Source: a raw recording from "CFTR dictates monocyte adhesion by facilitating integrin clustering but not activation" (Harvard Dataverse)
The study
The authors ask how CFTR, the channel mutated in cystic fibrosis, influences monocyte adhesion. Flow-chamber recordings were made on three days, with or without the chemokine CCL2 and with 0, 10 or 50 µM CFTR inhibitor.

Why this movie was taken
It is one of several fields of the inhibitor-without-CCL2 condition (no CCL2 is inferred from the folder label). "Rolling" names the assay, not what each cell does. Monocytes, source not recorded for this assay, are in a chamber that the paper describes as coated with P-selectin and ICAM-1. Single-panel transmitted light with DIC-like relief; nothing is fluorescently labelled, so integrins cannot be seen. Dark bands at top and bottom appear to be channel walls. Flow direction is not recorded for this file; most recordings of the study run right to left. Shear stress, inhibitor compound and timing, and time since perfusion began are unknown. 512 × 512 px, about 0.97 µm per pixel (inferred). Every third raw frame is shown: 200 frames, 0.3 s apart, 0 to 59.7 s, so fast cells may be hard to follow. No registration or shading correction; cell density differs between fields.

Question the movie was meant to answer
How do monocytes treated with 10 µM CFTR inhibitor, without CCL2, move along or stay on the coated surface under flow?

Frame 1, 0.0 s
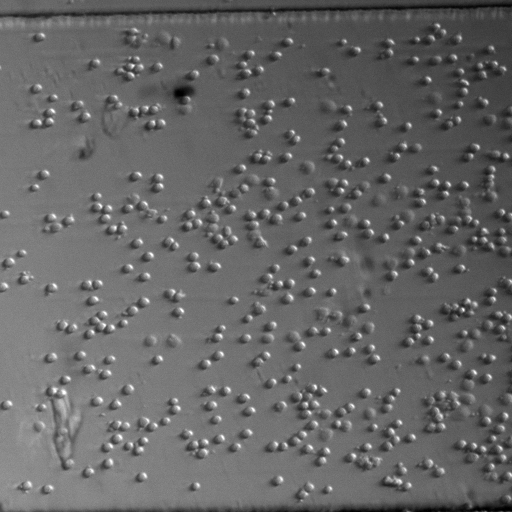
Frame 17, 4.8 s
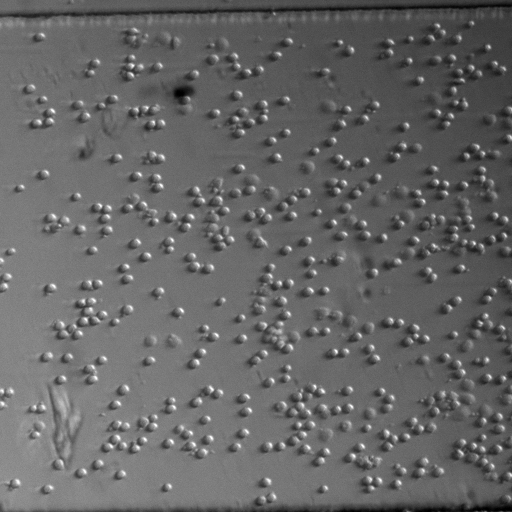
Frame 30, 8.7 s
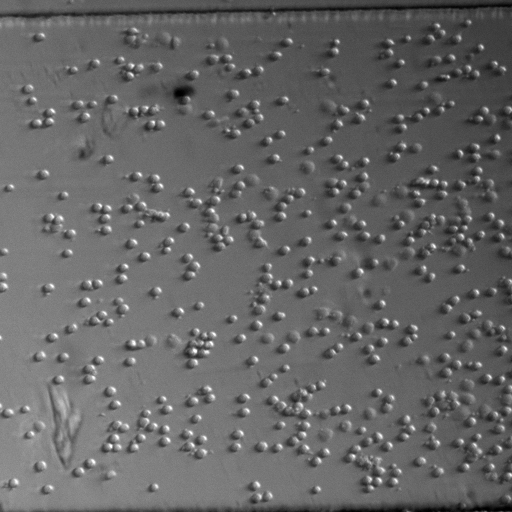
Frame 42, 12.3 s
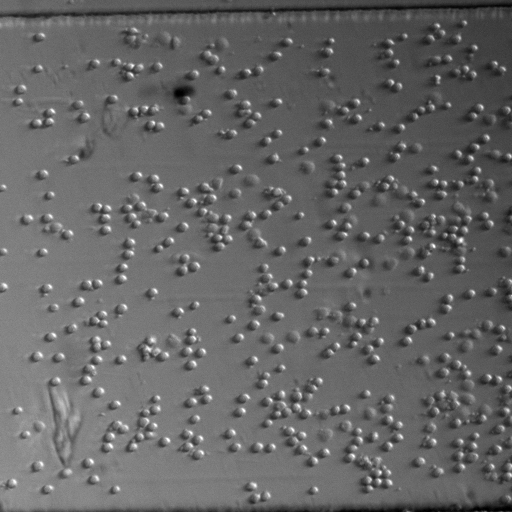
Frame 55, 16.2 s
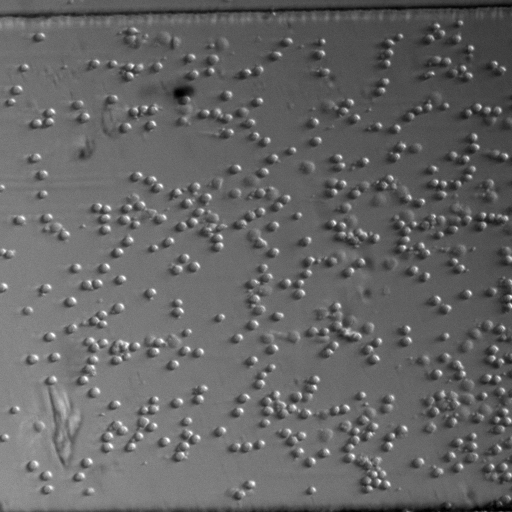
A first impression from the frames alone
Holding has memory: many monocytes hold for the whole minute, far more than random switching would leave. The notes measured about half of the focused cells holding over any 3 s and about fifty of several hundred staying within about 4 µm for the minute. If every cell redrew its chance of holding independently every 3 s, twenty intervals would leave essentially none. So either cells differ lastingly in grip, or some have entered a long-lived arrested state. Without CCL2 and without visible spreading, the cause is open: β2 integrins primed by P-selectin contact, very high PSGL-1, patchy coating or nonspecific sticking. The dwell-time distribution may say more than a mean speed or one holding fraction, and it might explain why sister fields differ so strongly. The thresholds differ (1.5 versus 4 µm), so the argument is qualitative.

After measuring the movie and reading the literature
Some monocytes stop outright while neighbours keep rolling
In this one-minute recording 72 of 323 tracked monocytes (39 confirmed by a strict picture match) stayed put while others kept rolling, more than one random release rate predicts, but stopping beside rolling is ordinary and its cause, including flow rate, was not tested.

Untested first: no integrin or selectin block, no uncoated floor, no flow-matched vehicle field and no measured shear exist here, so the cause of holding cannot be settled. What can be tested is whether holding is random, and it is not.

The picture jumps 3.6 px between frames 77 and 78, about the reader's 4 µm limit. After correction 72 of 323 sharp cells stay within 4 µm for the minute. Thirty-nine of the 72 match their first image well at the end, 33 under a stricter rule; the rest are tracked without gaps but often crowded.

The chance of holding over 3 s is 0.16 after a non-hold and 0.96 after ten holds. One release rate predicts 37 survivors against 72. If only the 39 verified holders count, it predicts 19 and still loses clearly to two rates. A continuous spread of rates fits nearly as well as two, so a sharp two-state switch is not proved, only lasting differences in holding.

Some cells enter the stopped state during the movie: 23 of 160 rollers, 19 of them at a place that was empty before. Cells that keep moving differ only modestly from one another (ICC 0.21). Holders are scattered, with extra pairs only at touching distance. Spreading is a hint only. A few strips show cells becoming wide faint discs and median relief falls more in holders, but strong loss is no commoner than in movers (6/29 v 5/38), and newly arrested cells show none.

The suggested link to sister-field differences is not established. Field 4 repeats the pattern (75/313); four other movies have 1 to 10 holders each. In vehicle field 1 speed rises about tenfold near 20 s, streaks lengthen to the eye, and 40 of 45 holders release. A flow increase is the likeliest reading, though my automatic streak measure did not confirm it. The main movie and field 4 stay in a slow regime, so flow may explain much of the field difference. Fields and doses should not be compared without it.

Commitment: a stopped class beside rolling cells, about 75%, in this movie. Firm neutrophil adhesion on P-selectin without chemokine is published (PMC5291781), as are P-selectin-triggered integrin activation and longer stops on ICAM-1 (PMC9692129). The source paper was unreadable. What remains new is a dwell statistic in monocytes with inhibitor; its practical value is a caution to register the jump and match flow.

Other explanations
1. One random release rate: rejected even with only verified holders. <3%.

2. Low flow rather than a special cell state: about 60-70% for the differences between fields, possible for much of the holding. In vehicle field 1 (one movie) median speed rises from about 0.2 to 2.4 µm/s near 20 s, and background cells change from short smears to long streaks (by eye). 40 of 45 cells that had held for 15 s then released by 30 s, against 9 of 109 in the main movie and 15 of 118 in field 4 (lost tracks counted as released). Against: automatic streak length failed to confirm a speed difference, shear is unknown, and the main movie shows no step.

3. Lasting cell differences (e.g. PSGL-1): not excluded; the Lomax fit is compatible. Weak persistence among movers and 19 mid-movie arrests argue that it is not the whole story. ~15%.

4. Sticky spots: no excess of holder pairs within 30 or 60 px, but an excess within 15 px (12 v 6.4, p = 0.025; field 4 15 v 7.7, p = 0.009). This goes against pure independence: touching cells may shield each other, or spots may be small. Broad patches unlikely; ~10%.

5. Nonspecific sticking, activated or dying cells: ~20%, untested.

6. Artefact: <5% (see tried and rejected). Shares overlap, since causes can act together.

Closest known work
Nearest opened: PMC5291781 (passages), human neutrophils adhere firmly to immobilized P-selectin in flow without chemokine. Left as new: only the dwell statistics, in monocytes with CFTR inhibitor, in one movie plus one sister field.
PMC9692129 (opened, passages): P-selectin activates neutrophil beta2 integrins under flow; ICAM-1 lengthens tethers, with a two-peaked lifetime distribution. Differs: sub-second to second tethers.
PMC5663538 (opened, passages): rolling persistence on P-selectin differs between cell types. Differs: not arrested against rolling cells in one field.
PMC13685610 (opened, passages): rolling then chemokine-induced arrest; no dwell memory in the passages read.
PMC3849276 (not opened, search abstract): PSGL-1 ligation increases HL-60 adhesion to ICAM-1.

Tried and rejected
Stage jump as the cause: it hides holders, since 24 rather than 72 pass 4 µm unregistered. Replacement: tested by patch, strips and a worst-case refit. Track swaps as arrests: possible in 4 of 23, spot empty in 19. Every-third-frame excerpting: cannot create a minute of unbroken holding at 0.3 s, but loses fast cells and could miss brief excursions. No projection or averaging was applied to the movie. Faint discs: left out by a sharpness cut. Broad sticky regions. Streak length as a flow gauge: noise-dominated, not used.

